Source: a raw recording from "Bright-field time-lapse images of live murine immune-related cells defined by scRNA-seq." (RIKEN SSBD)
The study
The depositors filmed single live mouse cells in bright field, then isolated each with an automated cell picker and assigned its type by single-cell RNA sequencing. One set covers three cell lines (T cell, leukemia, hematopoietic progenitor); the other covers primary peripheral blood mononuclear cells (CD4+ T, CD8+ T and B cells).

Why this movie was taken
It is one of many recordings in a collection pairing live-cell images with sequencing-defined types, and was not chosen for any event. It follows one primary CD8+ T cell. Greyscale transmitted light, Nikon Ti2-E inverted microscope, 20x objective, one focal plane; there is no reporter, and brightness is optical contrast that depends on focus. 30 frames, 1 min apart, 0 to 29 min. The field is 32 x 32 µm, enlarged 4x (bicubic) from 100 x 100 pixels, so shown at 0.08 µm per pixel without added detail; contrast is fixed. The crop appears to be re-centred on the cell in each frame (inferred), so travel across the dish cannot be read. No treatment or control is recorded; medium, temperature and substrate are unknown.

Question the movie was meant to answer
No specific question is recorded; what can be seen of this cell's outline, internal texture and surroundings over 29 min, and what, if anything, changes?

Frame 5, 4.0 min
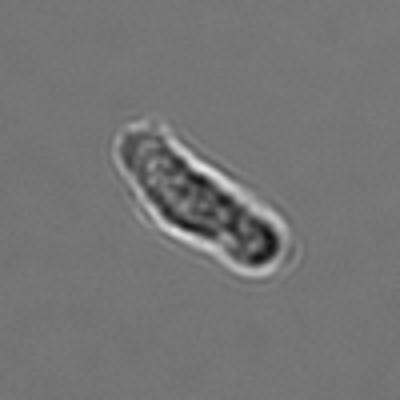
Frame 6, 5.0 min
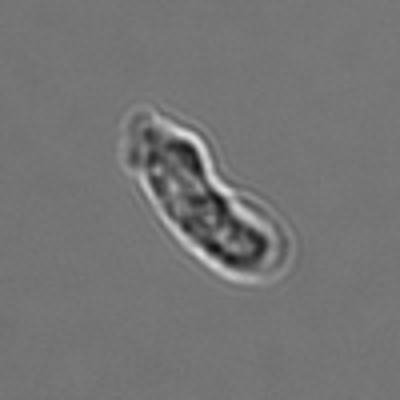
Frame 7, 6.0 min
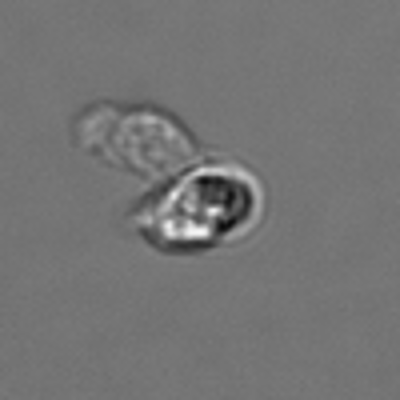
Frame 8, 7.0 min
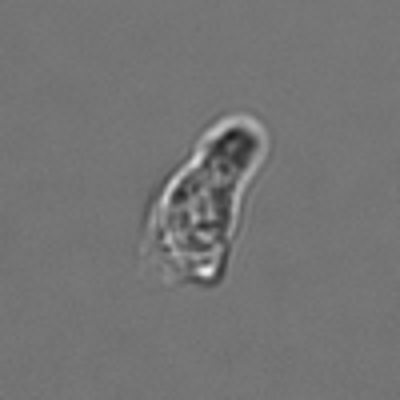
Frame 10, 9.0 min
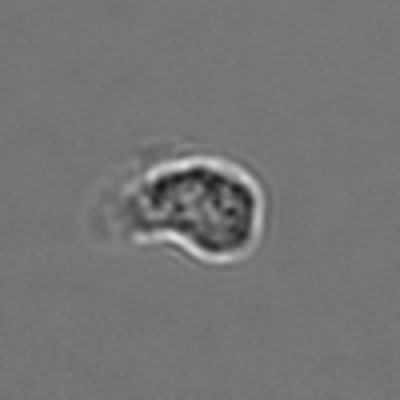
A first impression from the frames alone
Protrusions keep returning to the same side of the cell for about 25 min, through two full and several partial roundings. Seen: from 4 min on, nearly every thin sheet or lobed margin faces the left half of the field (4, 5, 7, 9, 10, 11-12, 15, 17, 18, 19, 20, 22, 23, 25, 28 and 29 min). The knob, stalk or smooth blunt end faces right or upper right in almost every elongated frame from 7 min. This holds before and after the nearly circular stages at 13 and 16 min and the ovals at 21 and 27 min. Exceptions are brief: the ambiguous teardrop at 8 min, small extra fringes at 10 min, the loop at 22 min and one of two sheets at 26 min. The notes stress polarity being lost and proposed a rear mark only for 27-28 min. Established: crawling T cells have some directional persistence, and a stable rear or an outside cue (chemical gradient, flow) can bias the front. Inference: the cell may keep an internal axis through rounding, or be responding to a constant cue nobody recorded. It assumes the crops are not rotated and that the cell did not change identity at 6 min.

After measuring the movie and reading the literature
T cell's front keeps facing the same way
One crawling CD8+ T cell from mouse blood kept its thin front edge on the same side in all 22 scorable frames over 25 minutes, including across three brief near-round moments, but one of three other shape-changing cells did not, and ordinary steady crawling could explain it.

Tests that would separate memory, persistence and an outside cue cannot be run here: there are no same-well neighbours, no faster frames and no polarity label. An automated front measure also failed to confirm the effect cleanly (17 of 26 frames left). What follows rests on blinded hand scores.

In those, the first reader's observation holds for this one cell. After shuffling, rotating and mirroring, all 22 scorable fronts in frames 5-30 decoded to the left half, R = 0.79. The first four frames face up, so the cell turned once and then held.

The background mottle shifts between crops by translation only, so a path can be rebuilt, and crop rotation is unlikely. The cell ends 66 um to the left. Its front points along the preceding step in 19 of 24 frames (above all 24 circular shifts), so the fringe behaves like a leading edge. It does not predict the next step (15 of 24; 17% of shifts as high). Nor did travel always follow it: in steps 13-18 the cell moved 17 um down with its mean front left. Stage or fluid drift may contribute; five of five other movies show net motion down-right.

The wording "two full roundings" is too strong. At 12-14 min the outline is near round but fringes remain on the left. Only 16 and 21 min are near-round without a scorable front, one frame each. Across three near-round stages the front changed by 13, 30 and 5 degrees. A full random reset would seldom do that (0.005), but persistence would: the cell's non-round changes average 37 degrees. A walk built from its own turns gives this alignment in 2-4% of runs, without correction for selecting this movie.

The behaviour is not general. Of three other shape-changing cells, one keeps a side but may be carried along, one does so partly, and one has no preferred side (R 0.07) and changes as much across round stages (61 degrees) as elsewhere (66).

The most likely reading is persistent crawling with an axis only partly dismantled when protrusions briefly retract; that mechanism is inferred. An unrecorded cue remains possible. The nearest paper opened shows that a stable uropod goes with a stable migration axis in T cells (PMC2808253); related work describes centrosome bias (PMC12457651), resistant rears in neutrophil-like cells (PMC8595366) and varied persistence among T cells (PMC7237209). Left as new is a three-event description in one primary cell. The record contains no such analysis, and no source paper was found.

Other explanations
1. Constant external cue biasing the front left: about 20%. For: the front stayed left even when the cell moved down. Against: none recorded; frames 1-4 face up. The needed test, neighbours in the same well, cannot be run.
2. Specific memory that survives complete loss of polarity: about 10%. For: changes of 13, 30 and 5 deg. Against: only 2 of the 3 stages include a frame without a scorable front, and each lasts one frame; plate8_15 shows no smaller change across round stages (61) than elsewhere (66).
3. Passive flow or drift setting the front: about 4%. For: five of five other movies have net displacement down-right (-75, -19, -44, -59, -37 deg), though plate8_15's net is only about 20 um of a 133 um path; main also moves down in steps 13-18. Against: main's front and net travel (-166) do not point that way. Whether the mottle belongs to dish or camera is unknown, so stage drift is not separable.
4. Crop rotation, identity swap at 6 min or scorer bias: about 1%. Translation-only matching argues against rotation; steps around 6 min are small (2.5, 3.2 um); a swap with a touching cell is not strictly excluded; bias is limited by blinding.

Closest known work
Nearest: PMC2808253 (opened): T cells with a stable uropod, which can dictate the migration axis, move persistently; microtubule disruption gives unstable polarity and frequent turning. Same: stable rear, persistent axis. Differs: CXCL12-stimulated CCRF-CEM cells; no axis measured across rounding in the passages read. Left as new: only the front angle before and after near-round stages in one primary mouse CD8+ T cell (3 stages).
PMC12457651 (opened): in CEM T cells after chemokine, the actin cage opens preferentially near the centrosome (median 37.5 deg, n = 60). Differs: first polarisation only.
PMC8595366 (opened): neutrophil-like cells with a strong rear resist reversal, and some revert after transient stimulation; cites earlier directional memory after removal and return of chemoattractant. Differs: HL60 in channels, optogenetics.
PMC7237209 (opened): T cells in zebrafish vary in speed and coupled persistence; its persistent-walk model includes pauses. Differs: tracks, no front side in passages read.
PMC10562802 (opened): naive human T cells adhere intermittently; CCL21 stabilises polarity. Differs: human, known stimulus.
PMC2276041 (opened): CD4+ T cells in collagen alternate persistent and local movement. Differs: 3-D.
PMC9154114 (opened): direction-dependent memory in neutrophil tracks.
PMC9282860 (abstract only): working memory in cells in changing gradients.

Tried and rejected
Faint-area centroid as front measure: spoiled by the optical halo. Halo-weakness vector: mean cos 0.37 with hand scores, R 0.66, mean -112, 17/26 left; it gives a direction even for round frame 17, so it looks optically biased. It counts as failure to confirm by machine, not as support. Cross-movie matching of the mottle: peaks not clearly above chance, so the pattern's origin is undetermined. Rayleigh p values are not used, as successive frames are correlated. Front versus next step: no significant link. Raw data: excerpting matters, since the depositors' re-centred crops hide travel and neighbours and one-minute sampling hides what happens between frames; frames were not averaged or projected, and 4x enlargement cannot choose a side. Consistent left fronts are unlikely to be a cropping product, because other movies handled the same way show other or no preferred sides, though optical asymmetry limits faint fringes.

